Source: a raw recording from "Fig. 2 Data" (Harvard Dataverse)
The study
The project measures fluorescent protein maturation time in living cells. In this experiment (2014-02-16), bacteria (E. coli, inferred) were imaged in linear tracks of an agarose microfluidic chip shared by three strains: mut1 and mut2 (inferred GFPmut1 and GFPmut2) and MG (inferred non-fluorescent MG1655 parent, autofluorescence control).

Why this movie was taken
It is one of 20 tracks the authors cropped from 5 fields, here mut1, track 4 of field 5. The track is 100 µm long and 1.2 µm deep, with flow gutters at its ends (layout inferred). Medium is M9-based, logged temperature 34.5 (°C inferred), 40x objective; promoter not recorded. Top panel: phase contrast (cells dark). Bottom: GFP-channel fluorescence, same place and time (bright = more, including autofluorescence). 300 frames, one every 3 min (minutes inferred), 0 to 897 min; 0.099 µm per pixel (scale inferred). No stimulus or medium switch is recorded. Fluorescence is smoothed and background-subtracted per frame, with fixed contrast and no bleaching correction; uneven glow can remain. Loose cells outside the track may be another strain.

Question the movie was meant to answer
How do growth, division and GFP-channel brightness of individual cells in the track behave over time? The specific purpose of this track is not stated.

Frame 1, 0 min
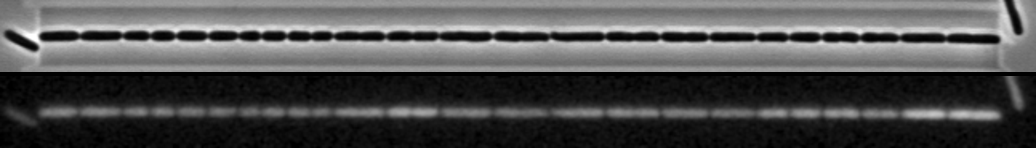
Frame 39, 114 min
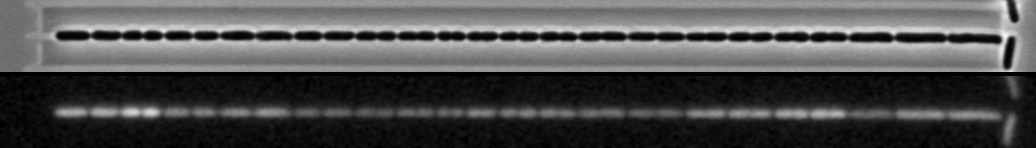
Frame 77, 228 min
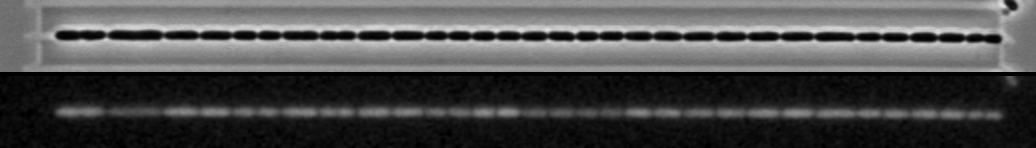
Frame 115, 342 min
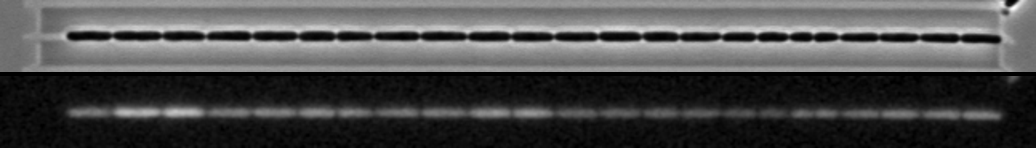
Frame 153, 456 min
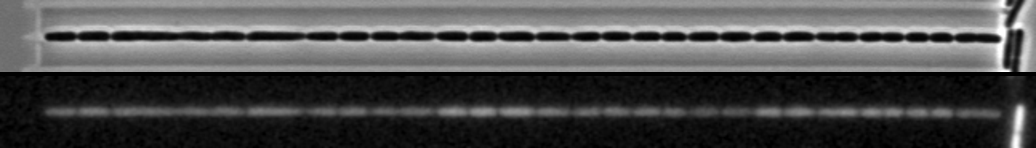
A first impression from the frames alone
Sister cells fail in opposite ways: one elongates without dividing, the other stalls. Seen: two sisters born at about 2.5 µm separate in fate. One grows past 8 µm without dividing, while the other nearly stops near 4-5 µm and does not visibly divide before leaving. Their neighbours keep growing. Established: SOS-induced SulA can block division without stopping elongation. Inference: shared damage inherited from the mother may have hit different processes, for example a division block in one and loss of an essential locus or of biosynthesis in the other. Neither is shown, and two unrelated accidents remain possible.

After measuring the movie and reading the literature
Two sister bacteria stop growing, one much later
In one observed pair, two sister bacteria born normal-sized from a normally growing mother both almost stopped elongating, one after about 25 minutes and the other after about an hour as an undivided filament, which hints at, but does not prove, a shared inherited fault.

What is missing comes first. The cause cannot be tested here: there is no DNA, SOS or toxin marker. The pattern is one event, and the test for its exact form found no second case in five other movies.

The two bright cells are sisters, and both are abnormal, but the first reading needs correcting. Tracking follows them to one division at 213 min. Their mother grew at 0.020 per minute and split evenly at 4.0 µm after 33 min, without warning. Both daughters began at a normal rate (1.02 and 1.16 of the median). Sister 232 reached 3.0 µm in about 21 min and then nearly stopped, gaining only 1 µm in 69 min and leaving undivided. Sister 233 passed normal division size, kept full speed to 6.7 µm, then slowed to about a fifth of normal near 8 µm. The reader missed that it divided at 297 min, pinching off a 1.5 µm end piece. So they did not fail in opposite ways: both lost elongation, 36 min apart. GFP concentration rose in both as growth failed, as expected if dilution falls before synthesis does (inference).

Most neighbours grew at 0.018-0.026 per minute meanwhile. The exceptions, beside 233, are daughters of the aunt, who was slow herself and divided unevenly; her granddaughters recovered. Kinship and place are confounded for those cells.

Is the pairing more than coincidence? Three of 465 testable cells in this movie arrested strongly and two are these sisters. Over six movies, 4 of 926 pairs had both sisters below 0.4 of the median, against 0.24 expected, and 2 of 835 without the most clustered track (p=0.0005). But two of the four pairs share a clade, the other slow pairs were slow from early on and mostly divided, and sister rates correlate anyway (PMC7932692). Of pairs born normal and then arrested, there is only this one. Two other measurable filaments had normal sisters, and arrested cell 108 had a normal sister.

I favour a fault inherited by both daughters (about 70%), with DNA damage the likeliest kind (about 40%). Cells with engineered breaks and high SOS filament, grow on and eventually stop (PMC9136515), as 233 did. Septal chromosome breakage can hit both daughters (PMC5638614), but after a delay this mother lacked.

The individual parts are known. What may be new is only the paired, staggered record in unstressed cells, not found in a limited search; the source paper could not be opened. Scoring both sisters of every arrested cell with an SOS reporter and nucleoid label would decide it.

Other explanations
1. Two unrelated accidents: about 12%. For: n=1 of this form, chosen after the fact; filaments elsewhere have normal sisters (2 of 2 measurable). Against: 3 of 465 base rate of strong arrest.
2. Ordinary inheritance of slow growth (sister rate r=0.57, 0.43, 0.56 in the three field-5 mut1 tracks; known from PMC7932692): about 15% as the whole account. For: explains the other slow pairs, and the aunt. Against: initial relative rates of the two sisters were 1.02 and 1.16, followed by abrupt slowing at different times.
3. Local starvation, clogging or squeezing: about 3%. Against: most neighbours grew at 0.018-0.026/min and the pair stayed arrested over some 700 px of travel. For: 264/265 next to 233 were also slow for a while, but they are the aunt's daughters, so place and kinship are confounded there.
4. Dimer guillotining or terminus loss as the specific cause: about 10% (a sub-case of the shared fault). For: can hit both daughters (PMC5638614). Against: there it follows a division delay in mutants; mother 210 had none.
5. Illumination or GFP burden as the source of damage: not testable; the sisters were not brighter than their mother before arrest (43-45 against 45-48).
6. Segmentation or mis-pairing: excluded by eye and tracking.

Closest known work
Nearest opened paper: PMC9136515 (passages). Same: filamentation with continued growth that 'eventually stops' in high-SOS E. coli in a mother machine. Differs: engineered breaks, SOS reporter, one lineage kept and the sister discarded. What is left as new is only the paired record: both sisters of one unstressed division followed to staggered arrest.
PMC5638614 (passages): in recB mutants one daughter loses the terminus and stops; in dif mutants both daughters lose it after a division delay. Differs: mutants, marked locus, delay.
PMC7932692 (passages): sisters share growth rates for generations. Differs: normal variation, not arrest.
Abstracts only, not opened: PMC5862497 (heritable terminus breaks in recB), PMC6959608 (DSB repair delays division), PMC6532838 and PMC11578582 (asymmetric damage partition, usually one slow and one fast daughter).

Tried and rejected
First stall census mostly caught cells cut off at track ends; restricted to track interior and small fit residuals. Fluorescence-aided tracking failed in the MG control; repeating without fluorescence still left 50 merges. A repeat-offender lineage was rejected: all 30 live cells at frame 80 and all 28 at frame 100 descend from one founder (63), so arrested cell 108 sharing that ancestor means nothing. Threshold check: both sisters <0.30, 2 of 926 (null 0.06, p=0.0003); <0.25, 2 of 926 (null 0.03, 0 of 4000). Born normal then arrested: 5 cells of 2089, 1 pair, the discovery pair (null 0.003, p=0.0027, circular). Filament-plus-arrested-sister pairing did not repeat: in 2 of 2 other measurable cases filament and sister both grew normally. Projection, averaging and excerpting: single-plane frames, every frame kept, both sisters seen in raw phase frames, so these could not have made the arrest; fixed threshold adds a small length offset common to all cells. A septum below phase resolution in 232 cannot be excluded. Smoothing, gamma and background subtraction affect only the GFP figures, which were linearised but not bleach-corrected.

